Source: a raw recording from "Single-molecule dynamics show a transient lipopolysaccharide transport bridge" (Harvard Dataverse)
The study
The authors label one subunit at a time (LptA, B, C, D or E) of the machine that carries LPS from the inner to the outer membrane, and film single molecules in bacteria (inferred to be live Escherichia coli). Some recordings are for tracking movement, others for spot lifetimes; conditions include induced LptC variants, an LptC-LptA fusion, and LpxC inhibition, with controls.

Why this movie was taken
It is one of several recordings of labelled LptB, the cytoplasmic ATPase of the inner-membrane complex, in cells with an arabinose-inducible LptC-LptA fusion. Here the fusion is induced (concentration unknown); the collection also has uninduced controls. The subunit is inferred from strain numbers; tag and dye are unknown. Grey is LptB fluorescence in TIRF, which lights only the cell side next to the coverslip. Cell outlines are not shown. 150 consecutive frames, 0.50 s apart, 0 to 74.8 s, from a 200 s recording; no stimulus during the movie. The view is a spot-rich 30.7 µm square, 0.080 µm per pixel, smoothed, with a static background subtracted and fixed contrast; the brightest spots saturate. No bleach or drift correction. Spots can vanish by bleaching, blinking or leaving the lit zone; some may be dye on the glass. Brightness and spot counts are not comparable between movies.

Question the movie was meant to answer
How do single LptB spots behave over time when the LptC-LptA fusion is induced, and how long does each stay visible in one place?

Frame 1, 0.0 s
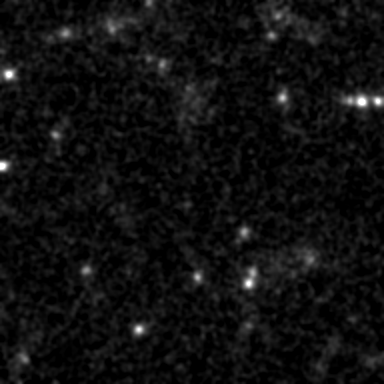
LptB is the ATPase of the Lpt machine. In known work, two LptB copies sit under LptF and LptG on the cytoplasmic face of the inner membrane, and their ATP cycle pulls LPS out of that membrane. LptC passes it to LptA, which bridges the periplasm to LptD and LptE in the outer membrane. A complex joined to the bridge should be tethered at both ends and barely move, whereas a free one should diffuse in the inner membrane. Here the cells make an LptC-LptA fusion, so the recording asks whether LptB stays in place and for how long when those two parts are covalently linked.

At the start, roughly a dozen compact LptB spots stand out, sharp enough that these molecules probably moved little during the exposure. Three lie in a row spanning about 2 µm, and another pair sits about 1 µm apart, spacings that would fit complexes sharing one bacterium, though no outlines confirm it. Fainter micrometre-sized hazy patches may be cells with fast-moving or out-of-focus LptB, or autofluorescence. The brightest spots could hold several labels, or be dye on the glass. One frame cannot separate bridged complexes from slow free ones; persistence will be the test, with bleaching limiting it.

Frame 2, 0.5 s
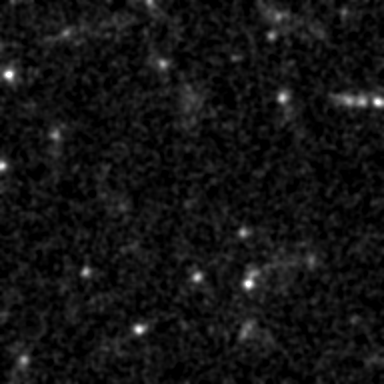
Most LptB molecules hold their place over this half second. Nearly all the compact spots reappear within about 0.1 to 0.2 µm, including the isolated ones and the brighter member of the close pair. Free inner-membrane complexes would often move a few tenths of a micrometre in that time, so this fits LptB tethered through the bridge. One interval is weak evidence, though, and dye stuck to the glass would look the same.

The row of three behaves differently. Its middle spot drops from saturated to about the level of its dimmer neighbour, while the outer bright one stays, and diffuse signal now reaches about 1 µm further along the same line. Perhaps one of several labels there bleached or blinked, or a mobile LptB left the spot and blurred along the cell's long axis. The shared line strengthens the idea of one elongated bacterium. Elsewhere, a faint spot within a hazy patch fades out, with cause unresolved.

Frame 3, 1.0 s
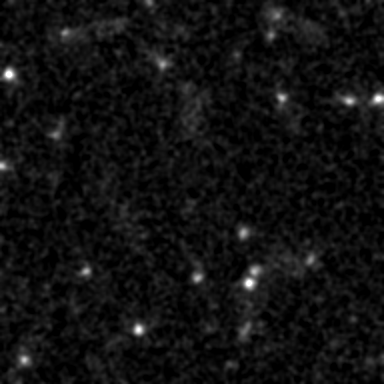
LptB in this field seems to fall into two classes: most molecules stay fixed, while a few in the row appear to move or change brightness. The isolated spots and the brighter member of the close pair have now held position for a full second, within about 0.1 to 0.2 µm. That strengthens the case for tethering, though dye on the glass would persist too.

In the row, the middle spot has gone and the diffuse tail has shrunk, while the inner spot, about 1 µm away, has brightened and stretched along the shared line. One mobile LptB may have slid along the cell and slowed near the inner spot, but bleaching of the middle label plus blinking of its neighbour would look similar. The outer spot shifts only about 0.2 µm. In the close pair, the dimmer partner sharpens and brightens, perhaps an LptB that moved less during this exposure, or simply blinking.

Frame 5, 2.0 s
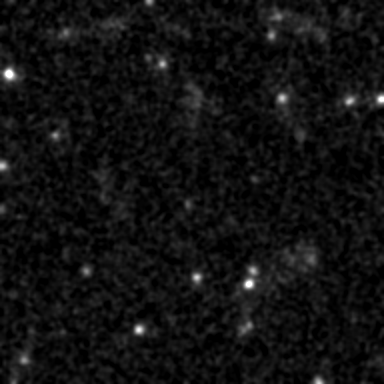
One fixed LptB molecule is lost while most others stay held. The isolated spot about 3 µm from the close pair had stayed in place for the first second, but by 1.5 s it has gone in a single step, and it is still missing at 2.0 s. A one-step loss suits one label bleaching or entering a dark state. Release of LptB from its tether is also possible, because a freely diffusing molecule could blur below detection, but no clear haze appears nearby.

Near the pair, another LptB spot loses its compact shape at 2.0 s and becomes a patch 1 to 2 µm wide. That looks more like a molecule starting to move within a cell, though one label bleaching over existing haze could look similar.

In the row, the inner LptB is compact again and stays put, so its stretched shape was brief, and any mobile molecule beside it has left or gone dark. The outer LptB has crept about 0.3 µm away from it since the start, so it is slow rather than strictly fixed. The other bright spots have held for 2 s, still consistent with tethering or dye on glass.

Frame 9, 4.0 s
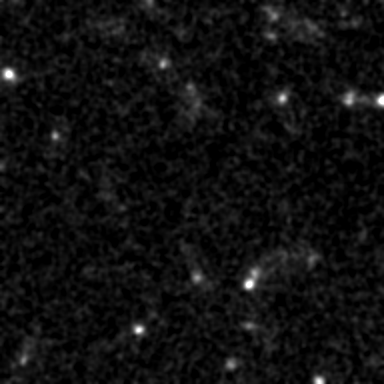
LptB seems to exist in two states within the same cells: a held one and a mobile one. In the row, diffuse signal flanks the inner spot at 2.5 to 3.0 s, disappears, then bridges the gap to the outer spot by 4.0 s, while both spots stay put. I suggested earlier that the mobile molecule had left or gone dark; more likely one keeps moving along this cell. Next to the close pair, a hazy arc nearly 5 µm long, present since the start, runs from the dimming partner, and the neighbouring fixed spot briefly gains a tail of 2 to 3 µm. Both shapes fit LptB diffusing along inner membranes, probably not yet built into a bridge.

Two more fixed spots vanish abruptly, one by 2.5 s and another after 3.5 s, by bleaching, blinking or release. Below the pair, LptB signal that was stretched over about 1 µm from 0.5 to 2.0 s has tightened into a compact dim spot by 3.0 s, so a molecule that was moving slowly there now seems to be held. The brightest spots have held for 4 s, but dye on the glass remains possible.

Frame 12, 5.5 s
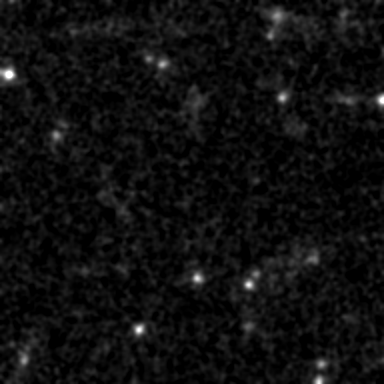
LptB at the inner position of the row has probably lost its held molecule while a mobile one remains. It stays compact through 5.0 s, then at 5.5 s only a faint streak about 2 µm long lies along the cell line, with the outer spot unmoved. Release into the inner membrane would look like this, but so would bleaching of a held label over a molecule already diffusing there.

The opposite change may be occurring in an upper cell. Where there was only haze at 4.0 s, a second spot forms about 1.2 µm from a fixed one by 4.5 s and stays through 5.5 s, perhaps an LptB captured by a bridge, or a dye recovering. The dim spot below the pair has also stayed compact since about 3 s.

Elsewhere, an isolated fixed LptB gains a tail at 5.0 s that becomes a separate patch about 2 µm away, while the spot itself stays: one molecule held, probably another diffusing past it. A lower spot that flashed up at 4.0 s fades out by 5.0 s, cause unresolved.

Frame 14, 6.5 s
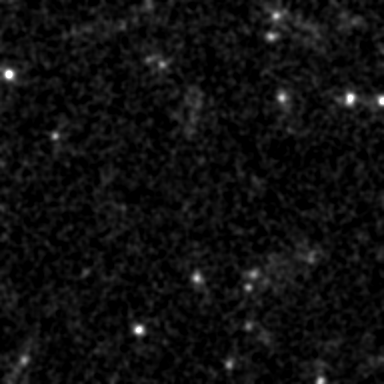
LptB at the inner position of the row is held again, so I was probably too quick to call that molecule lost. The streak shrinks to faint haze at 6.0 s, then a saturated compact spot forms by 6.5 s where the streak had been brightest. A mobile LptB recaptured at a bridge would look like this. The new spot is brighter than the one held from 2 to 4 s and lies about 0.2 µm from it, so a single label simply returning from a dark state at the same site fits less well than a different or additional LptB; a neighbouring LptD-LptE site could hold it.

In the close pair, the brighter LptB drops abruptly at 6.0 s but leaves a dim compact spot that persists. Since each complex carries two LptB copies, one of two labels may have bleached while the complex stayed put.

In the upper cell, the newer spot has now lasted 2 s, which favours stable capture over a passing molecule. Near the lower edge, one LptB spot sharpens as another fades to haze, too far apart to link. The brightest spots remain fixed.

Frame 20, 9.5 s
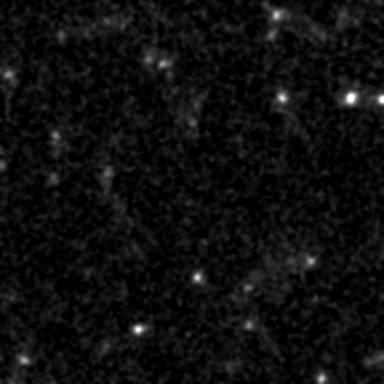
LptB is being held at some sites for only seconds. A compact spot near the upper field edge forms at 7.0 s, stays put through 9.0 s and is gone at 9.5 s. Another appears from almost nothing at 7.5 s, about 3.5 µm from an older fixed spot, and is still there, dimmer, at 9.5 s. The first fits capture from the mobile pool followed by release, though dye blinking would look the same. The second has no haze around it to draw from, so dye landing on the glass or leaving a dark state is at least as likely.

The hazy arc beside the close pair persists while the pair fades, and its far end sharpens into a spot by 9.0 s, perhaps a mobile LptB slowing or being captured there. An isolated fixed LptB repeatedly shows a tail of about 3 µm, again suggesting held and mobile molecules in one cell.

A saturated spot, steady since the start, drops sharply at 9.5 s. Either one of several labels bleached, or the whole spot was lost partway through this exposure. The row's inner LptB has now held for 3 s since it reappeared, favouring stable recapture or dye recovery over a brief pause.

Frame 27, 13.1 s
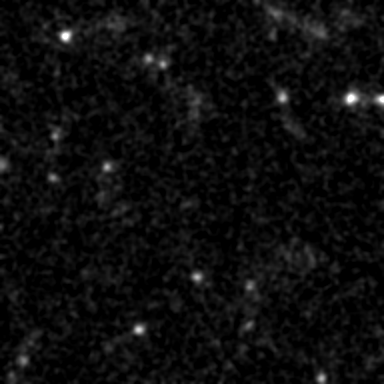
LptB molecules are passing both ways between the mobile and held states. In a cell near the top, the haze spreading 4 to 5 µm from a faint site gives way first to a dim spot by 10.5 s. It smears at 12.0 s, then turns saturated at 12.6 s and stays put at 13.1 s. A mobile LptB captured at a bridge fits, although haze remains in the cell, so a second molecule or a label leaving a dark state is also possible.

The opposite occurs in the upper right cell, where a compact LptB at 9.5 s dissolves by 10.0 s and signal spreads along a streak about 5 µm long. The rest of the cell gains roughly as much signal as the spot loses, so this is probably release rather than simple bleaching.

The saturated spot that dropped at 9.5 s has no compact core left by 10.0 s, only faint haze, so the whole spot was lost within about a second.

The site at the far end of the arc beside the close pair blurs by 10.5 s, sharpens again at 12.0 s and is haze at 13.1 s. Rather than the stable capture I considered, this suggests brief, repeated pauses. Several fixed spots persist throughout, consistent with long-lived tethering or dye on glass.

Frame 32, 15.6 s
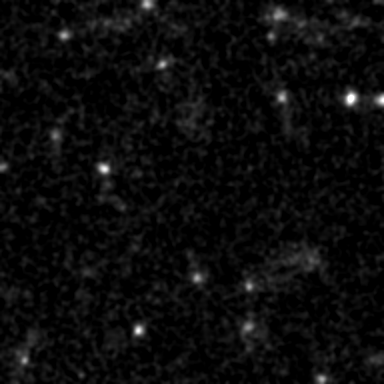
LptB continues to switch between mobile and held states, and one site now seems to gain a molecule. A spot with a trailing haze of about 3 µm, compact by 13.1 s, brightens to saturation at 14.1 s and stays bright through 15.6 s, shifting by only about 0.2 µm. A mobile LptB captured beside the held one would fit, but haze remains, so a dye recovering or several mobile molecules are also possible.

In the upper right cell, the long streak breaks up and a compact spot forms near one end by 14.6 s, probably recapture after the earlier release. Below the former close pair, the long-lived dim LptB gains a second compact spot about 0.8 µm away at 14.6 to 15.1 s, gone again by 15.6 s while the first stays: a pause of about a second, or a blink.

The saturated LptB near the top holds for about 3 s, then drops sharply at 15.6 s, leaving a dim spot in place. In the upper pair 1.2 µm apart, the newer member vanishes at 15.6 s without a clear smear, so bleaching or blinking is at least as likely as release. The two bright row spots stay put.

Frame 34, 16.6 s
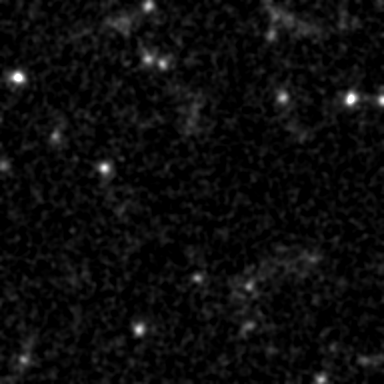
LptB is still exchanging between mobile and held states, with gains and losses within one second. At the far left, a faint patch through 16.1 s is replaced at 16.6 s by a saturated compact spot. Capture of a mobile LptB could concentrate its spread-out signal this way, but dye recovery or landing on the glass would look similar; one frame cannot show whether it is held. In the upper pair, the member that vanished at 15.6 s is back at 16.6 s, within about 0.1 µm of its old place. A gap of about a second at one point fits a label blinking, or the same tethered LptB briefly leaving the lit zone, better than a new capture.

In the upper right cell, compact LptB reappears about 0.8 µm along the cell at 16.1 s and then spreads into a streak about 4 µm long, while a dimmer neighbour stays put. The movement, and the rise of signal elsewhere in the cell, favour release after a short stay over bleaching. By contrast, the dimmed spot near the upper left vanishes by 16.1 s with no rise in the haze around it, more like bleaching or blinking. The two bright row spots remain fixed.

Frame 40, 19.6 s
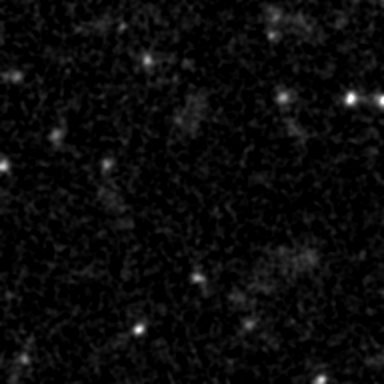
Several short-lived LptB holds end in this interval. In the arc beside the former close pair, a compact LptB site persists to about 18.6 s, then gives way by 19.1 s to broad haze along some 5 µm, while the far-end site also blurs. The haze was already there and does not become stronger as the spot goes, so bleaching fits as well as release. This haze is about 2 µm across, too wide for one bacterium, so two or three cells probably lie side by side and its sites need not share a membrane.

The site that appeared to gain a molecule at 14.1 s dims in steps after 18.6 s. Its tail broadens into a patch 2 to 3 µm away, and a weaker spot remains within about 0.4 µm. One LptB probably left while another stayed, although bleaching over existing haze is possible.

At the far left, the saturated level I read as a possible capture lasted one frame, but a dimmer spot stayed until it smeared at 19.6 s. In the upper pair, the LptB held since the start is lost at 19.6 s, after about 19 s, while the newer, flickering member stays. No new haze appears beside it, so bleaching is likely. The row's two bright spots remain fixed.

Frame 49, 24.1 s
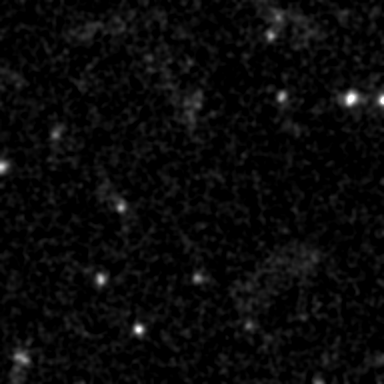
LptB in one place goes dark or mobile while another is held about 3.6 µm away. The site that was dimming at 19.6 s has lost its compact spot by 20.1 s, leaving a streak no stronger than before, so release and bleaching both fit. A spot forms at the streak's other end by 22.1 s, then both ends show faint signal at 22.6 to 23.1 s. At 23.6 s the first end is sharp while the other is dim; at 24.1 s the first is empty and the other is sharp. A single-span inner-membrane protein in E. coli diffuses at about 0.4 µm²/s (PMC4276291), under 1 µm in half a second, so one shuttling LptB is unlikely. Two molecules, each pausing or blinking at its own end, fit better, and the sharp bend between the ends may even mark two abutting cells.

An upper fixed LptB lasts through 23.1 s, then gives way to faint, spread signal at 24.1 s, perhaps release. In contrast, a bright spot appears by 24.1 s near the lower left where no haze preceded it, so dye recovery or landing on glass rivals capture. The arc stays hazy. The row's bright spots remain fixed beyond 24 s.

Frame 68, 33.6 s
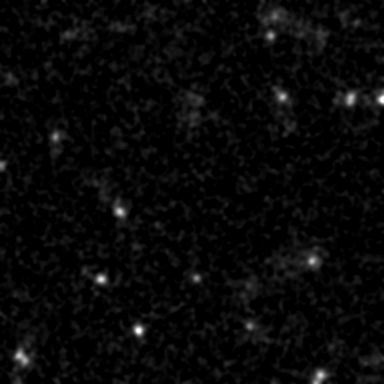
LptB at the row's inner site probably loses one of several labels while staying held: it is still saturated at 27.6 s, then dimmer from 28.1 s onwards, without leaving its place. Faint signal on either side along the cell line means one LptB could instead have left the site. The left-edge spot also drops by about 28 s but remains in place, favouring partial bleaching. The opposite happens at a long-lived site near the lower left corner: from about 28 s a second, saturated spot lies some 0.5 µm from the resident one and is still there at 33.6 s, probably another LptB held in the same cell or a dye recovering.

In the arc group, LptB stays spread as haze through about 30.6 s. A compact spot then forms at the far end by 32.1 s and is brighter at 33.6 s, with haze remaining. This fits recapture from the mobile pool, but earlier holds at that end were brief.

The upper site I read as a possible release at 24.1 s shows a compact spot again from about 25 to 29 s, then loses it by 30.6 s, so blinking or repeated capture both fit. The isolated spot that appeared at 24.1 s has now lasted over 9 s, consistent with stable tethering or dye on glass.

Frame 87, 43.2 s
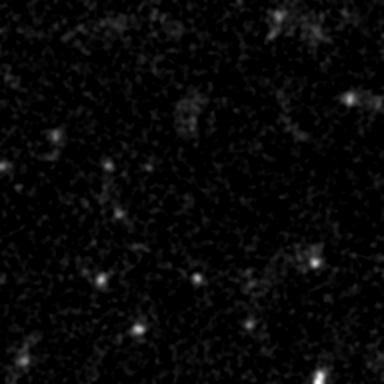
LptB at the row's outer site, held there since the start, leaves or goes dark: it slides about 0.3 µm toward the inner site between 35.1 and 36.1 s, drops at 36.6 s and has no compact spot by 37.1 s. The slide suggests its hold had loosened, and a diffuse patch near that place at 43.2 s would fit release. The rest of the cell does not brighten, however, so the label may have bleached, and this site lies at the field edge, where a molecule could pass out of view. The inner LptB stays fixed.

In the arc group, the far-end LptB has now been held for about 11 s, far longer than its earlier pauses, favouring stable tethering. A second site, nearly 4 µm along the arc, forms by 36.6 s, peaks at 40.2 s and dissolves into haze by 43.2 s, like a transient capture.

An upper right LptB held since the start persists through 39.7 s, then gives way at 40.2 s to the faint streak that had flanked it all along. That streak does not strengthen, so bleaching over a mobile molecule is as likely as release. Where the two ends alternated, both are compact at 38.2 and 43.2 s, again fitting two LptB molecules. One of them has wandered about 0.7 µm since 24 s, so a hold there is not rigid.

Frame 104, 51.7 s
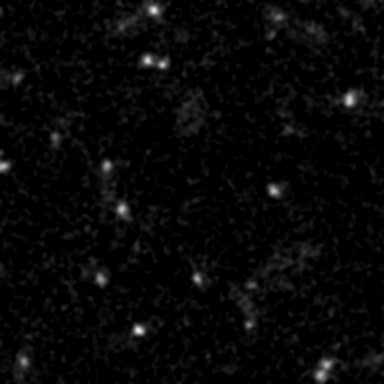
LptB in the arc group leaves its long-held far-end site. The spot there, present since about 32 s, is still compact at 44.7 s but gone by 45.2 s, so what I called stable tethering lasted only about 13 s. Signal elsewhere in the group rises by about as much as the spot loses, which would fit release, but much of that rise is the site some 4 µm away, which brightens in the same frame, peaks at 46.2 s and dissolves into haze by 50.2 s. It was already dimly occupied before the far end emptied, and 4 µm in half a second is too far for one membrane complex, so at least two LptB molecules are likely, perhaps in neighbouring cells. Repeated brief holds at one place suggest a favoured docking site, perhaps an available LptD-LptE.

At the alternating ends, one stays held while the other comes and goes. This supports two molecules, one tethered and one visiting or blinking.

Near the top, a bright spot appears by 46.2 s and stays. The upper pair, both members dark since about 30 s, also returns, one at 48.2 s and the other at 51.7 s, each within about 0.1 µm of its old place. Exact reuse of both sites, with little preceding haze, fits labels recovering from long dark states or new LptB captured at the same docking points, but not chance dye landing on glass. Several fixed spots persist.

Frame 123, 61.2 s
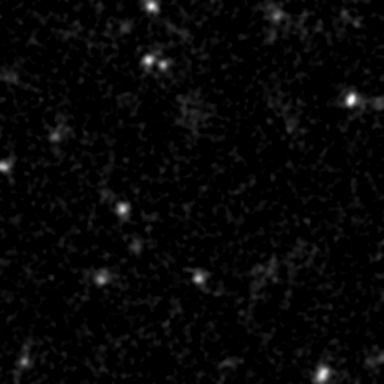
LptB losses here are mostly abrupt. At the alternating ends, the visiting LptB loses its compact spot by 53.2 s, leaving a faint streak until about 56 s, while the other end dims briefly but stays held. The streak was there before and does not gain signal, so this is at least as likely bleaching or blinking as release. In the hazy arc group, signal gathers into a bright compact spot at 56.2 s and is gone by 56.8 s; another forms about 0.8 µm away at 58.7 s and fades by 59.7 s: two captures of about a second each. Their dimmer neighbour, about 3.3 µm away, has stayed since the first seconds and goes at about 59.5 s, one of the longest holds here.

Two isolated spots disappear differently, in single steps with no new haze nearby, so bleaching or blinking is likelier. One goes by 53.2 s after only about 2 s in an area with no visible cell, perhaps dye touching the glass; the other goes by 55.7 s after holding unchanged since the start. Such losses would cut holding times short.

The upper pair has now held about 10 s since both members returned, so these are not passing molecules.

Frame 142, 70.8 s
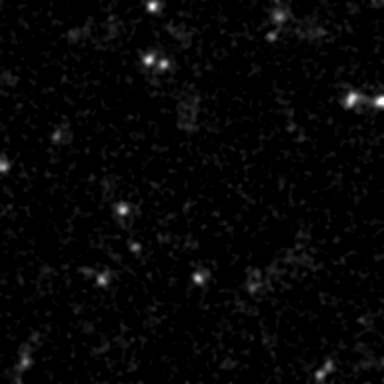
LptB is held again at the row's outer site, empty since about 37 s. Haze about 2.5 µm from the row's inner LptB condenses into a bright compact spot by 62.8 s, within about 0.3 µm of where the earlier molecule sat for 36 s, and stays put for 8 s. Because the signal was already spread there, capture of a mobile molecule fits better than dye landing on glass, and reuse of the place suggests a standing docking point such as LptD-LptE.

In the hazy arc group, LptB gathers by 67.3 s, peaks at 69.3 s and is mostly spread again by 70.8 s, another hold of only a few seconds. A spot near the lower edge lasts only from about 62 to 64.3 s.

A saturated, elongated lower right spot becomes two weaker ones about 1 µm apart by 68.8 s, so it probably held more than one label and one LptB moved and was held again; partial bleaching plus a separate arrival could look the same. The upper pair has now lasted about 19 s since it returned, consistent with stable tethering.

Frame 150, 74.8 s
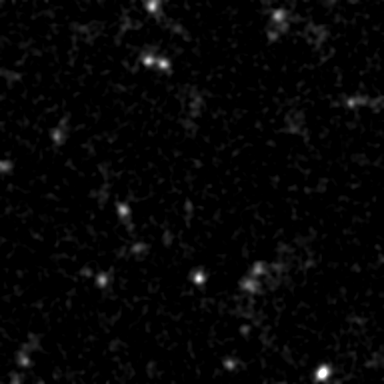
LptB at the row's outer site leaves its held state or goes dark again: the spot stays saturated through 72.8 s and is gone by 73.3 s, about 10 s after it was captured. A faint streak along the cell remains at 74.8 s, but it is no stronger than before, so bleaching over an existing mobile molecule is as likely as release. The inner LptB, 2.5 µm away, dims at 71.8 s, and the signal left is centred about 0.2 µm from the bright spot, close to where LptB sat in the first seconds. One of two neighbouring labels was probably lost.

The two weaker lower right spots draw together and form one compact site by 72.8 s, saturated from 73.3 s. I read their separation as LptB moving and being held again; that second hold was only brief, and the molecule may have rejoined its partner, unless one label bleached and another recovered.

In the cell beside the row, a mobile streak condenses at 72.8 to 73.3 s, then spreads again, a pause of about a second. The arc group shows similar brief holds. The upper pair has lasted about 23 s since it returned, so LptB holds here range from about a second to tens of seconds, with bleaching and possible dye on glass limiting interpretation.

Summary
In the Lpt machine, LptB's ATP cycle pulls LPS from the inner membrane. LptC passes it to LptA, which bridges to LptD-LptE. An LptB-containing complex joined to that bridge should be held; a free one should diffuse. In this movie, with the LptC-LptA fusion induced, LptB appears as fixed compact spots and as haze or streaks up to 5 µm long, probably mobile molecules within cells, and some sites switch between the two. The row's inner site dissolved at 5.5 s and held a brighter spot by 6.5 s; its outer site held until about 36 s, emptied, and was filled again from 62.8 to 72.8 s. In the arc group, probably two or three bacteria side by side, LptB held at the far end from about 32 to 45 s, while other sites were visited repeatedly for seconds. The two alternating ends, 3.6 µm apart, carry at least two molecules. Other spots dimmed in place or vanished without haze, more like bleaching or blinking. One isolated spot lasted all 74.8 s.

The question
This movie answers the question partly. LptB spots stayed in one place from about one second (72.8 to 73.3 s) through several seconds (67.3 to 70.8 s), 13 s (arc group, 32 to 45 s) and 55 s (an isolated spot lost in one step) to at least 75 s. The longest are cut off by the ends of this excerpt. Release is best supported in the upper right cell at 10.0 and 16.1 s, where signal elsewhere in the cell rose as the spot was lost; other losses beside streaks (19.1, 36.6, 53.2, 73.3 s) brought no such rise and may be bleaching. The field's total signal fell by about two thirds, so bleaching is substantial, and dye on the glass could inflate long holds. Two uninduced recordings from the same dataset also show haze, fixed spots and holds over 10 s. Of spots seen for at least 2 s, 25 and 31% lasted 10 s or more there, against 27 to 39% in four induced recordings, so these excerpts do not show that the fusion lengthens holding. Staying put is also not proof of a bridge: another inner-membrane protein, TonB, is confined within about 0.27 µm (PMC5147803).

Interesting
1. LptB returns to the same places. The upper pair's sites each went dark, for gaps of about 1 to 32 s, and refilled within about 0.1 µm; the row's outer site refilled after 26 s within about 0.3 µm. This could mark persistent docking points, such as LptD-LptE, or a tethered label blinking. The tight return and the one-second gap favour blinking in the pair; the haze before refilling favours capture in the row. I am fairly sure of the reuse, unsure of the cause. Two-colour LptB and LptD imaging, plus blinking measurements on fixed cells, would test it.

2. One hazy patch, about 3 µm long in the upper middle, never gains a bright compact spot. Averaged over the movie it resolves into two parallel strips about 1.2 µm apart, so it is probably two neighbouring bacteria, and its signal falls by about half. Their LptB may find no bridge, or this may be autofluorescence. Confidence in two cells is good, in the cause low. Outlines, unlabelled cells and a per-cell fusion reporter would help.

3. One of the alternating sites wanders about 0.7 µm between 24 and 40 s and returns by 49 s, while an isolated spot stays within about 0.1 µm. Bridges may drift, the cell may move, or neighbouring sites may be used. The movement is clear, its cause is not; tracking with outlines and fiducial beads would separate these.

